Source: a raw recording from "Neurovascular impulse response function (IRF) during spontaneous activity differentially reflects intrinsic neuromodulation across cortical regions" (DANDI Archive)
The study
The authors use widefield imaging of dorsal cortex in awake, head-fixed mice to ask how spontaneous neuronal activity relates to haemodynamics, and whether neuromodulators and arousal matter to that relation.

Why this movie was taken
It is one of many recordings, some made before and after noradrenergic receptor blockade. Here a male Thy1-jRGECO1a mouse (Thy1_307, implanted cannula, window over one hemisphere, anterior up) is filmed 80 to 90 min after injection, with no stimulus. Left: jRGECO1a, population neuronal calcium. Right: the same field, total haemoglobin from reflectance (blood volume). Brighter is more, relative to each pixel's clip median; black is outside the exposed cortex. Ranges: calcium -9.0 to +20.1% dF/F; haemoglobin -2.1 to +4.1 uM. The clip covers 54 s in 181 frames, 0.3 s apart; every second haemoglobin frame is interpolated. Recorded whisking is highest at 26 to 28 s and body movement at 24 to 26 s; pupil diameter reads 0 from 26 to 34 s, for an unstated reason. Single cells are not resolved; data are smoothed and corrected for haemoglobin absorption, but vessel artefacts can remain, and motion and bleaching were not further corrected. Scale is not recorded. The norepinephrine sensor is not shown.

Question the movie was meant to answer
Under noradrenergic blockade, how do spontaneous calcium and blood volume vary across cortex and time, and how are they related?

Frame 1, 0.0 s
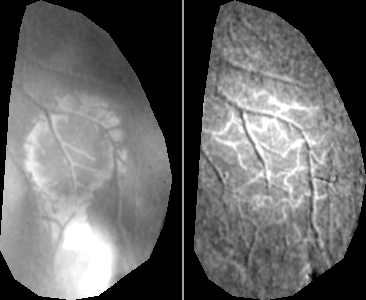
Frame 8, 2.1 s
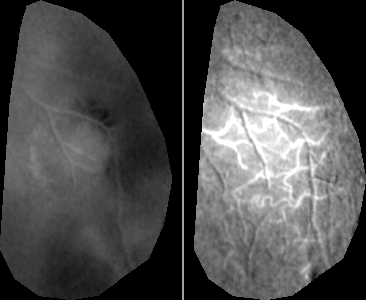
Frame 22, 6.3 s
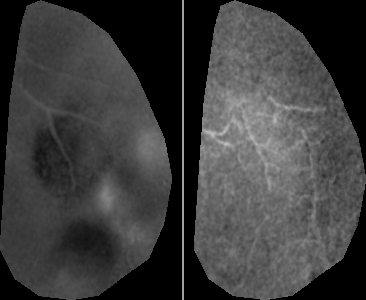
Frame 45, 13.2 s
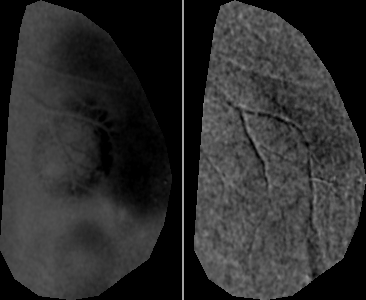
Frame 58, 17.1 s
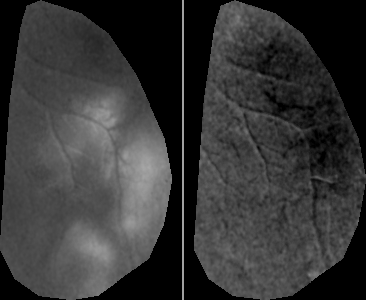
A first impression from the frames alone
The rim and interior behave as two populations that can move in opposite directions. The rim outlines the same territory when high (0.0, 21.6, 45.0, 47.7 s) and when low (18.3, 30.6, 46.2 s). Greater rim gain alone does not explain it. At 32.4 s an interior focus is active while the posterior rim is deeply low. At 46.2 s the rim is low around a higher interior and a medial focus. At 33.9 s the whole disc, interior included, is low. The rim is also much more sharply bounded than the blurred lateral and posterior bursts, which suggests a superficial source such as layer 1 dendrites or axons. My guess is that the rim and the segmented strip beside it are dysgranular or border cortex around a limb representation, which stays engaged when sensory relay drive to the interior is weak. The notes say the ring is absent before injection and present with the same outline at 30 to 40 min, so drug or brain state may expose it.

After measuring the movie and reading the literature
Sharp cortical ring encloses the pre-drug active patch
In one mouse, a sharply outlined patch of mid-cortex activity seen before noradrenaline-receptor blockade was replaced afterwards by a sharply outlined ring around it; as a whole the ring rises and falls with its interior, and local opposition is no commoner than elsewhere in cortex.

What the claim needs and cannot have here: vehicle, natural sleep, raw fluorescence, limb maps and depth imaging. Cause, layer and cortical area are therefore untested, and all of it rests on one mouse.

The ring is real. A sharp annulus outlines the same territory when bright and when dark and has the same outline 50 minutes earlier (gain maps correlate 0.94). Its edges are about twice as steep as features elsewhere. The haemoglobin variance map shows arteries and no ring.

The first reader's key frame is also real: at 32.4 s an interior focus is at +3.2 % while a rim spot is at -4.7 %. At 46.2 s the contrast is deeper rim rather than opposition. But such opposition does not mark out the rim. Point pairs across the rim-interior border are opposed in 5.6 % of frames, pairs elsewhere in 6.0 %. Whole rim and core correlate at 0.97 and oppose in 0 of 181 frames at 1 %, or 2 of 181 at 0.5 % with independent masks. The rim is predicted from its neighbours as well as other cortex is (R2 0.95 against 0.96); what differs is gain, 1.19 against 1.04. Against this reading, rim residuals are larger and weakly shared, ICA finds a rim component at 30-40 min, and a ring-specific signal of about 1 % SD would be missed.

The comparison with baseline gave a different result. Before injection the crisp zone is a core of two adjoining patches; in both blockade clips it is mainly the annulus around them. All 9 baseline windows favour the core map and all 18 blockade windows the ring map, with templates from other data; the rim-to-core amplitude ratio goes from 0.67 to 1.14 and 1.22. Overlap is small but not zero: 96 pixels against 290-493 when the core map is rotated. Two other treated mice show sharp bands but no closed ring (0 of 2), without baseline.

Could processing have made it? Median subtraction, linear display scaling and 0.8-1.5 px smoothing cannot create a sharp ring. Dividing by the authors' F0 could amplify one if F0 is low there. Sampling every 0.3 s hides shorter lags, and 54 s of 600 s per recording may not be typical. The field shifted 6 px between baseline and blockade, so a remount, or tissue change after injection, is a serious rival.

The nearest paper opened, PMC9243138, shows activity moving from barrel field to dysgranular border after nerve injury. A closed ring in spontaneous calcium after noradrenergic blockade was not found in print.

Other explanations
1) Two independent populations, about 10-15 %. For: 32.4 s (+3.2 against -4.7 %). Against: even that pair's traces correlate 0.78; opposition rate 5.6 against 6.0 % elsewhere.
2) Tissue or optical change after injection (fluid, oedema, local drug front from the cannula), or lower F0 in the ring raising dF/F, about 30 %. For: feathered, vessel-bounded lobes; one mouse; drug route and F0 unknown; the field shifted about 6 px between baseline and blockade. Against: outline steady for 50 min; HbT vessels aligned across both post clips (corr 0.84-0.87).
3) Fixed anatomy, expression, window defect or focus alone, about 10 %. Against: gain maps anticorrelated before and after (-0.29). A remount with focus change may contribute.
4) Haemoglobin-correction artefact, about 5 %. Against: no ring in the HbT SD map.
5) Sleep-like immobility rather than drug: not separable. Ring persists through the movement bout (r 0.86 with ring template, 24-28.5 s); core persists in quieter baseline bins (r 0.81, 27 frames, template not independent).

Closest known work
Nearest opened: PMC9243138 (passages). Dysgranular cortex around the mouse barrel field is functionally distinct; after nerve injury the touch-evoked intrinsic signal disappears from the barrel field and is enhanced in adjacent dysgranular cortex. Same: activity shifting from core to border. Differs: whisker area, days, evoked, injury. Left as new: a closed, sharp ring in spontaneous calcium within 30-40 min of noradrenergic blockade, seen in one mouse.
PMC7647397 (opened, passages): shallow sources make small spots, deep ones spread over mm; layer 1 contributes little steady fluorescence but may weigh more in dF/F.
PMC11177117 (opened, passages): comparable four-channel system; curved glass puts different depths in focus. No ring in passages read.
PMC6181368 (opened, passages): Thy1-jRGECO1a labels layers 2/3 and 5; layer 4 only in GP8.20. No ring in passages read.
PMC6342525, PMC7758068 (not opened; abstracts): local NREM sleep in sensory cortex; head-fixed mice often fall asleep.

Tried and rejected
Opposite-sign count in a check used values without median subtraction (necessarily zero); redone in checks. Nulls in a check used shorter spacing (8-12 px) than the rim test; replaced by matched 20-px triplets. Zero mask overlap used stricter and unequal radius limits; replaced by a threshold sweep with common limit and rotation null. Baseline core-template correlations in a check were circular; replaced by leave-one-out. Spatial ICA separates a whole-disc component and, at 30-40 min, a rim component; it leans toward the first reader but can split one gain-modulated field. Mutant-sensor movie not opened: no calcium signal.

